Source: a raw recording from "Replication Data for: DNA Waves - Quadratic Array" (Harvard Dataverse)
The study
The authors drive solutions of purified, stained DNA by pressure through a microfluidic channel with a square array of fixed micropillars. DNA length (1 to about 166 kbp), concentration, buffer and pressure vary between recordings. It is cell-free: nothing is alive or enzymatically active.

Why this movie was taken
It is one of many conditions, not chosen for what it shows. Phage T4 DNA (about 166 kbp), 422 ng/µL, in 5x TE with beta-mercaptoethanol (inferred 3%). Pressure changed from 0 to 2000 mbar during recording, at unknown times. Single-panel widefield fluorescence, 10x, mid-array (inferred). Grey is DNA-bound dye (YOYO-1 per the paper); brightness roughly follows local DNA amount and illumination. Pillars (about 18 µm pitch) and walls are dark. 475 frames, 63.1 ms apart, 0.00 to 29.93 s; exposure 19 ms; about 2.13 µm/pixel (inferred). Whole recording, but raw frames are averaged in equal time bins, blurring fast motion, and resized from 512 to 384 px. Contrast is fixed within this movie and not comparable with others. Fluid can pass several pillars between frames; flow direction along the channel is not recorded; single molecules are not resolved.

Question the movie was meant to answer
How, if at all, does the distribution of DNA fluorescence among the pillars change over the recording as the driving pressure is changed?

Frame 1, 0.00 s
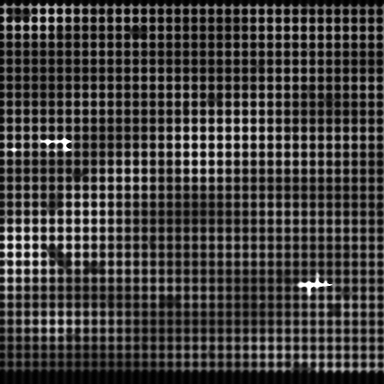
The system is a crowded solution of T4 genomes pushed by pressure through a lattice of fixed pillars. Each molecule is about 166 kbp, with a contour length of roughly 56 µm, but at rest it folds into a random coil only a few micrometres across. At 422 ng/µL, well above the estimated overlap concentration, neighbouring coils should interpenetrate and entangle. Flow through the gaps can stretch them faster than they relax, storing elastic stress. In other work, such viscoelastic solutions develop unstable, uneven flow past obstacles. Raising the pressure from 0 to 2000 mbar probes whether that stress redistributes the DNA.

At present DNA occupies nearly all the space between the pillars, but unevenly: YOYO-1 signal rises and falls smoothly over broad patches many pillars wide, without sharp-edged or regularly repeating bands. The patches could reflect incomplete mixing, earlier flow or partly illumination. A few extremely bright, branched bodies fill adjoining gaps and are probably trapped DNA aggregates. Small dim patches spanning a few pillars may be obstructions, debris or DNA-poor pockets; whether they stay put will help separate these. One frame cannot show whether the solution is moving, and the pressure at this moment is unknown.

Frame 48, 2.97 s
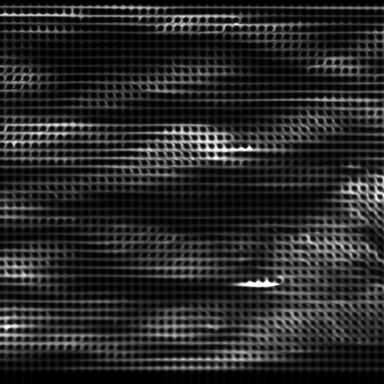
The T4 solution rests, then within about 0.3 s becomes a strongly uneven flow. The DNA patches, bright bodies and dim spots hold position until 2.21 s. By 2.34 s the gaps between successive pillars along each row have darkened and YOYO-1 signal lies in thin lanes between rows; in other square arrays, DNA-poor zones likewise form in these gaps (PMC10893274). By 2.46 s an oblique DNA-rich band crosses nearly the whole field, with smaller patches of either lean and dark regions around it. So sudden a field-wide onset implies that driving pressure rose. Probably the entangled coils are stretched faster than they relax, and elastic stress diverts flow across rows.

Field-wide signal also falls to roughly half by 2.97 s, which rearrangement within the field cannot explain; probably DNA leaves faster than it arrives, though dye loss is not yet excluded. The dim spots vanish at onset, so they were DNA-poor pockets or loose debris rather than fixed obstructions.

The lower bright body becomes streamlined and shifts about six pillars along its row, mostly after 2.46 s, with a hooked end still wrapped near a pillar. This weakens the idea of permanently trapped aggregates and suggests leftward flow.

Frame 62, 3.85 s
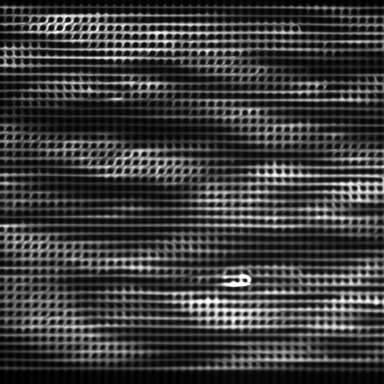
The T4 solution does not settle into fixed channels; its DNA-rich zones keep reorganising while the pillars stay fixed. The wide DNA-poor areas begin to break up by 3.28 s, and lanes and oblique patches soon alternate across most of the array. Field-wide YOYO-1 signal climbs back to about four fifths of its resting level by 3.85 s, beginning as DNA-rich zones spread in from the right, so lasting dye loss did not cause the dark regions. As a whole the pattern drifts left at roughly 0.4 mm/s while it changes. Probably, elastic stress repeatedly builds and relaxes in stretched, entangled coils, sustaining unstable flow. A start-up transient breaking up or a further pressure rise could each explain the change.

The bright body slips slightly leftward by 3.09 s, then by 3.28 s is folded into a hairpin. Its closed end stays snagged on pillars to 3.85 s with both arms trailing left, strengthening the inference of leftward flow. Each arm spans over three pillars, roughly 60 µm, so it is probably an aggregate rather than one 56-µm molecule.

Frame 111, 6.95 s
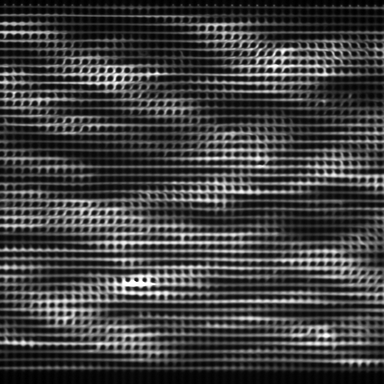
The T4 solution keeps flowing in a disordered but now sustained state: thin lanes and oblique DNA-rich patches of either lean reshuffle every half second without settling into channels. One dense patch, about ten pillars across, appears at 4.86 s and is gone from that place by 5.43 s. Persistence for three more seconds weakens the idea of a brief start-up transient and fits elastic instability under continuing drive, although the pressure is unknown. The pattern both travels and reorganises: it drifts left at roughly 0.4 mm/s, yet loses much of its resemblance within 0.2 s even after allowing for that drift.

The hairpin aggregate stays snagged to 5.43 s while the surrounding DNA reorganises, so it is pinned rather than carried by the flow. By 5.94 s it has straightened and slipped left, probably as drag pulled its bend free, and by 6.44 s it again wraps pillars farther left. By 6.95 s it has slid about eight more pillars left along nearly the same lanes. A second bright body shifts left about four pillars from 4.36 to 4.86 s, further supporting leftward flow.

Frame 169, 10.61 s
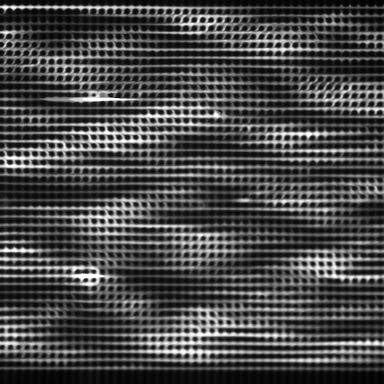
The T4 solution stays in the same disordered flow, with no visible step suggesting a pressure change. DNA-rich oblique patches and lanes reshuffle between successive views. A broad DNA-poor region near one side wall at 9.41 s has refilled by 9.98 s, again favouring redistribution over dye loss.

A large aggregate crossing the field shows how unevenly the fluid moves. Entering at about 10.1 s, it races left along a lane at about 2.7 mm/s from 10.23 to 10.36 s, then slows to about 0.7 mm/s where it meets an oblique DNA-rich band. By 10.61 s it has shifted about three rows toward the lower wall, following the tilt of the band's threads, and is stretching out along a lane again. Probably resistance is higher and flow crosses rows there, although brief snagging on pillars could also slow it. It still outruns the surrounding pattern, which drifts at roughly 0.4 mm/s.

The older looped aggregate creeps only about five pillars left from 7.58 to 10.61 s, averaging about 30 µm/s, and barely moves after 9.98 s. Its bend repeatedly faces right with arms trailing left, consistent with leftward drag. Probably it catches on pillars and slips as tension shifts between arms, while the surrounding DNA pattern keeps changing.

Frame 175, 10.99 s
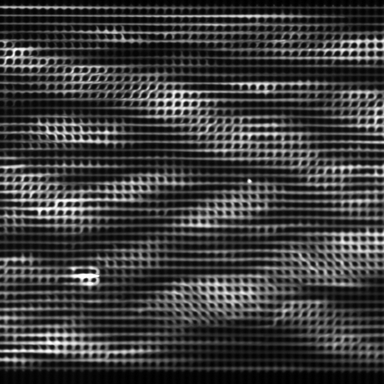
The DNA-rich zones now appear to be slow-moving flow structures rather than lumps of solution simply carried along. A patch right of the pinned aggregate creeps left by about a pillar per 63 ms, then thins into lanes by 10.80 s. In the lower array, neighbouring patches link into one long oblique band by 10.73 s, which drifts left while the region beside the lower wall becomes DNA-poor.

The aggregate that crossed the upper array speeds up once it is back in a lane, stretching into a long blurred streak by 10.67 s at no less than about 1.5 mm/s, and then leaves the field. Together with its earlier run at about 2.7 mm/s, this shows material in lanes outrunning the patches several-fold. Probably DNA passes through these bands, slowing, stretching and relaxing there as elastic stress shifts, although lane-to-lane speed differences could contribute.

The looped aggregate stays snagged as bands re-form around it. A bright speck appears at 10.86 s and holds position, probably newly caught on a pillar.

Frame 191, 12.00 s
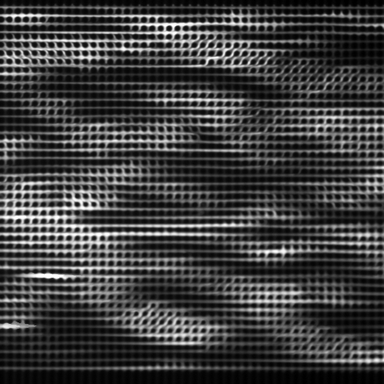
The T4 solution remains in the same disordered flow, but its DNA-rich patches now link into longer bands before breaking up. By 11.18 s two oppositely leaning bands meet mid-array; the one rising to the right stays recognisable to 11.49 s, drifting left, then fragments by 11.81 s. At the earlier estimate of 2.5 mm/s, the fastest fluid would cross the whole field in that time, so the band is more likely a flow structure that DNA passes through. New, differently placed bands by 12.00 s fit elastic stress building and relaxing repeatedly, with no visible sign of a pressure change.

The looped aggregate stays hooked until 11.81 s, even as DNA-rich patches sweep over it, while material lengthens along its middle lane. By 12.00 s the loop has opened into a single streak, its trailing end about three pillars farther left. Probably one arm was pulled around its pillar like a rope. The bright speck is gone from its place by 11.18 s, so its capture was brief.

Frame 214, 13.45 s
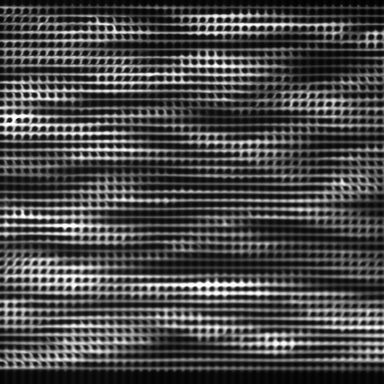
The T4 solution remains in unsteady, banded flow, which continues even after the large snagged aggregate leaves. Having lost its loop, that aggregate slides about four pillars left by 12.25 s, and only a remnant shows at the field's edge at 12.50 s. DNA-rich zones keep forming and dispersing where it sat, so its pinning is not needed to sustain the local pattern. More likely, stretching of the entangled coils around the pillars does so.

A dense patch in the lower array stays recognisable from 12.50 to 12.94 s, drifting left only about ten pillars per second (roughly 0.2 mm/s), then spreads into a fainter oblique patch by 13.20 s. This again suggests a flow structure that faster DNA passes through. A DNA-poor wedge beside the lower wall at 13.20 s has largely refilled by 13.45 s, too quickly and locally for dye loss to explain it.

A small bright body in the upper array creeps about three pillars left from 12.25 to 12.75 s, probably another aggregate catching and slipping. No pressure step is evident.

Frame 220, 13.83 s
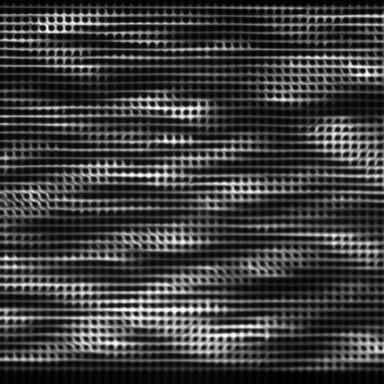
The T4 solution stays in unsteady flow, but its DNA-rich patches are linking into longer oblique bands. A mid-array patch drifts left about six pillars from 13.45 to 13.70 s (roughly 0.4 mm/s), faster than the last patch followed but still several times slower than the estimated 2.5 mm/s in fast lanes. It then joins DNA arriving from the right, and by 13.83 s forms a band rising to the right. Another such band builds below it and meets an oppositely leaning patch near the lower wall.

Within these rising bands, DNA crosses the gaps as threads tilted opposite to the band itself. If flow is leftward, DNA probably cuts across each band and changes lanes rather than following it, supporting bands as flow structures. A lane shift by stressed coils could trigger the same shift in neighbouring rows, linking patches, though chance mergers are possible.

The DNA-poor region near the upper right refills as a patch moves in. There is no clear sign of a pressure step.

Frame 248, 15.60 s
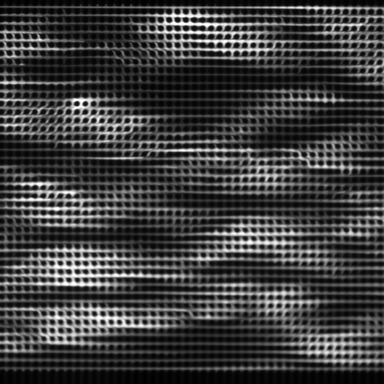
The T4 solution remains in unsteady banded flow, turning over most of its pattern every few tenths of a second while some dense patches last longer. One in the lower array apparently stays recognisable from 15.03 to 15.60 s, drifting left about 13 pillars (roughly 0.4 mm/s). At the estimated 2.5 mm/s, fast-lane fluid would cross the whole field in that time, again favouring a flow structure that DNA passes through.

A band sloping down to the right at 14.14 s contains threads tilted the other way, the mirror image of the rising bands. DNA therefore probably changes lanes in either direction, so neither the pillars nor the walls impose one slant.

DNA-poor pockets open in the upper array at 14.40 s and mid-array at 15.28 s, and each largely refills within about 0.3 s. By 15.60 s the rich patches look broader and blunter. Stress may be relaxing over wider groups of pillars, but one frame cannot distinguish that from fluctuation, and no pressure step is clear.

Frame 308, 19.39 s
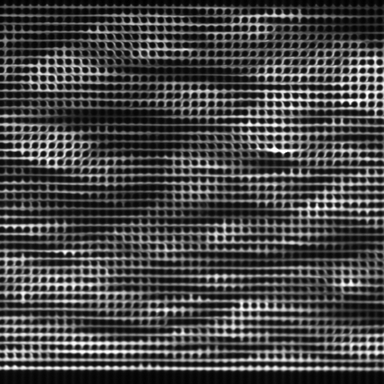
The T4 solution slows abruptly partway through this interval. Until 17.0 s its pattern drifts left at about 0.4 mm/s; between about 17.0 and 17.2 s the drift halves to about 0.2 mm/s, and it stays near that until about 19 s. So sharp a change most simply reflects a step down in pressure, though sudden upstream clogging is possible.

At 16.23 s, before the step, a DNA-rich band rising to the right spans about half the field, and its threads again tilt the opposite way. It has broken up by 16.86 s, so lane changes can align across many rows but only briefly. The broader patches at 15.60 s were therefore a fluctuation rather than the start of lasting relaxation.

After the step, patches keep their identity longer and DNA outlines individual pillars more sharply, partly because slower motion blurs less. By 19.39 s the DNA-poor regions are smaller and fainter; probably slower flow stretches the coils less, so fewer gaps are emptied. The lane beside the lower wall, dim at 15.60 s, is DNA-rich along its length by 19.39 s, showing that DNA repopulates even the wall region. An aggregate arriving as a thin streak hooks a pillar by about 17.4 s, holds until about 19.1 s and then slips left, so leftward drag persists.

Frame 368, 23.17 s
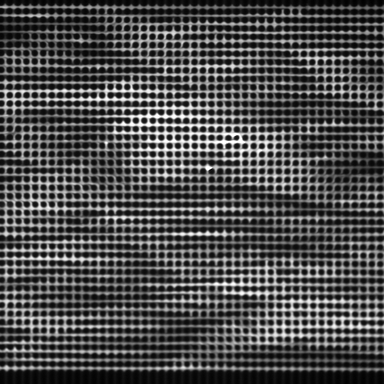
The T4 solution slows further, so its DNA-rich zones now outlast several successive views. Pattern drift falls smoothly from about 0.15 mm/s near 19.4 s to roughly 0.05 mm/s by 23.17 s. A long band rising to the right takes shape by 20.02 s, and from 21.28 to 23.17 s a dense patch in its upper part drifts left only about nine pillars, roughly 0.1 mm/s. Falling pressure is the simplest cause. Upstream clogging could also slow flow, and relaxing coils may thicken the solution, since entangled polymer solutions generally resist flow more at lower rates.

As the patch broadens, its threads lose their tilt and form a nearly square mesh around the pillars, while most DNA-poor regions become fainter and smaller. Field-wide signal rises by about a tenth, so DNA is probably accumulating, not only evening out. Probably the entangled coils have more time to relax in each gap, so fewer are diverted across lanes, yet lanes and oblique patches show that elastic stress persists.

The aggregate first hooked near 17.4 s slips a few pillars left, then stays pinned from about 20.65 s as the dense patch passes over it, so it did not anchor the patch. A second bright body, visible nearby from about 21.5 s, creeps left.

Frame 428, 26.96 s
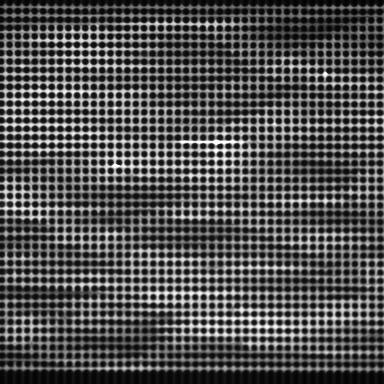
The T4 solution keeps slowing, and its DNA pattern settles from unstable bands into a slowly sliding square mesh. The compact aggregate first seen near 21.5 s slips left at about 90 µm/s near 24 s but only about 30 µm/s by 26.96 s. A speck in the upper right also slows after 25.70 s, so the deceleration is field-wide. Falling pressure is the simplest explanation, though upstream clogging remains possible.

Tilted threads nearly disappear by 25.70 s, after which patches mostly creep left rather than re-form. Probably coils now relax between pillars, so elastic stress no longer drives them across lanes. Field-wide signal climbs steadily to about a quarter above its first resting level. In other pillar arrays, DNA-depleted dead zones appear as flow rises (PMC10603618), so these zones are probably refilling as it falls, with a net gain of DNA.

Softer DNA-rich and DNA-poor patches survive, probably because entangled genomes diffuse too slowly to even out concentration. Unlike the earlier bands, they may be leftover lumps carried by the fluid, although they slide at only about half the compact aggregate's speed; DNA lodged between pillars probably lags behind the lanes.

The hooked aggregate opens into a streak about eight pillars long, its right end nearly fixed while its left end extends, so leftward drag persists.

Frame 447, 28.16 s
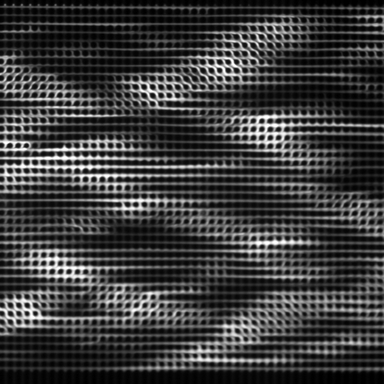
The T4 solution nearly stops, then jumps back into full banded flow, so the calming was reversible. Until 27.91 s the square mesh barely changes: the compact aggregate creeps left at roughly 20 µm/s and the upper-right speck holds position. The mesh persists, slightly softened, at 27.97 s. At 28.04 s the DNA is drawn into lanes along the rows, and by 28.16 s it fills thin lanes and oblique bands of both leans, separated by DNA-poor regions, with threads in the long rising bands again tilted the opposite way.

Such a field-wide switch within 0.2 s most simply reflects a pressure step up; sudden release of an upstream clog is less likely. Probably, faster flow again stretches entangled coils before they can relax, and elastic stress pushes DNA across lanes. For the first 0.1 s the old patches are still recognisable, swept left at about 0.8 to 0.9 mm/s. By 28.16 s the pattern barely resembles them, so leftover patches may seed the first bands but do not set the later ones.

The streaked aggregate has left its place. A hooked body near the left edge, in about the same lane with its closed end facing right, may be it, which would suggest renewed leftward drag.

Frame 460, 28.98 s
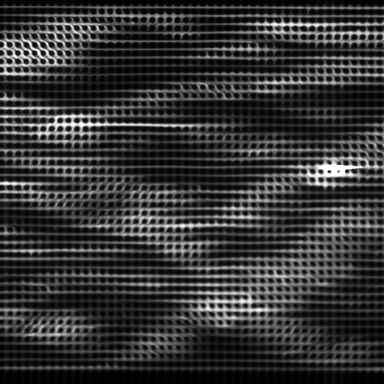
The restored banded flow persists, with no sign of the earlier calm mesh returning, so drive probably remains high. Field-wide signal has fallen by about two fifths from its level just before the jump, repeating the loss after the first onset; probably DNA is again swept out faster than it arrives.

A rising DNA-rich band in the lower array stays recognisable throughout this 0.8 s, its outline barely shifting although its edges and threads change. At the roughly 2.5 mm/s seen earlier in lanes, fluid would cross the whole field more than twice in that time. This is strong support for a flow structure that DNA passes through: arriving coils are probably stretched and diverted at roughly the same place. The upper rising band instead drifts left by several pillars before 28.41 s and then breaks up, so bands do not share one speed, and elsewhere the pattern turns over within a few tenths of a second.

The hooked aggregate holds until 28.29 s, slips left about one pillar by 28.41 s and is gone by 28.54 s, supporting renewed leftward drag. A much brighter body spanning several lanes enters at the right edge by 28.92 s, as expected for an aggregate arriving from upstream; whether it is caught on pillars is unclear.

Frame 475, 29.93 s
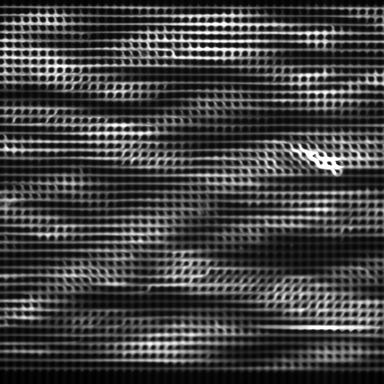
The T4 solution stays in strong banded flow to the end of the recording, so drive probably remains high. The lower rising band that had seemed nearly fixed fades by 29.17 s and is gone by 29.30 s, so its position was only temporarily favoured. By 29.80 s an oppositely leaning band crosses the same region, its threads tilted the other way, as expected if elastic stress repeatedly redirects stretched coils.

The arriving aggregate is caught on pillars: its right end holds from 29.17 s while its body draws out across about three rows. It lies parallel to the tilted threads of the rising band beside it. With leftward drag, it acts like a wind vane, supporting local flow that crosses lanes and cuts through the band. The aggregate may help hold that band, but similar bands form elsewhere without one.

Overall, DNA goes from resting patches to shifting bands, relaxes into a mesh as flow slows, then returns to bands, a reversible change consistent with pressure-driven elastic instability.

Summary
Entangled T4 genomes are pushed through fixed pillars. Flow that stretches the coils faster than they relax probably stores elastic stress, which diverts DNA across lanes. The solution rests until about 2.2 s, with DNA in smooth, broad patches. By 2.46 s it has split into thin lanes and oblique DNA-rich bands separated by DNA-poor regions, and total signal has dropped to roughly half by 2.97 s before recovering. Until 17.0 s bands of either slant link, break up and re-form, often within tenths of a second, while the pattern drifts left at about 0.4 mm/s. Near 17.1 s the drift abruptly halves, then decays further from about 19 s. By 23.17 s DNA in the dense patch forms a nearly square mesh, which then spreads, and total signal rises to about a quarter above its resting level. The mesh nearly stops by 27.78 s, probably because pressure fell and coils had time to relax. By 28.16 s banded flow has returned, with another transient loss of signal, and it lasts to 29.93 s. Bright aggregates snag, trail left and slip, indicating leftward flow.

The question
The movie answers this partly. The distribution clearly changes: smooth resting patches (0.00 s), shifting lanes and oblique bands (10.61 and 13.83 s), a more even mesh as flow slows (23.17 s, nearly stopped by 27.78 s), then bands again (28.16 to 29.93 s). The abrupt onsets and the abrupt halving near 17.1 s make changing pressure the simplest cause. A companion recording of the same solution at 0 to 1500 mbar shows the same sequence (onset near 2 s, sudden halving near 18 s, decay, jump back near 25 s, then another halving near 34 s), so upstream clogging is unlikely. The pressure trace is missing, so no state can be assigned a pressure or threshold. Elastic instability fits the pattern, but stress was not measured. Total signal changes as well as its pattern, so DNA probably leaves and enters the field; brightness is not absolute concentration, and frame averaging blurs the fastest motion.

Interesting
1. Threads within bands tilt opposite to the band. The aggregate caught at 29.93 s lies parallel to such threads, and the one crossing an oblique band from 10.36 s shifted about three rows in the threads' direction. DNA may cut through bands while changing lanes; other work reports flow in square arrays switching between two directions (PMC10893274). I am fairly confident of the geometry and moderately confident of the path. Tracer beads filmed at high speed would test it.

2. The pattern drifts at roughly 0.4 mm/s in sustained banded flow, while one aggregate followed across the field moved at about 2.7 mm/s in a lane, slowed to about 0.7 mm/s at an oblique band and then sped up. Bands may therefore be flow structures in which DNA slows, rather than carried lumps. In related arrays, concentration waves accompany DNA accumulating in vortices between pillars (PMC10603618). Confidence is moderate, because only one aggregate was followed and it may have snagged. Tracking sparse, differently labelled T4 molecules would test it.

3. Aggregates longer than a single genome hook pillars, open and slip. They may be tangled or crosslinked DNA that locally perturbs flow, but bands persist without them, so they are probably not required. Confidence is high for snagging and low for composition. Filtering the sample, or adding nuclease or protease beforehand, would test their makeup and influence.

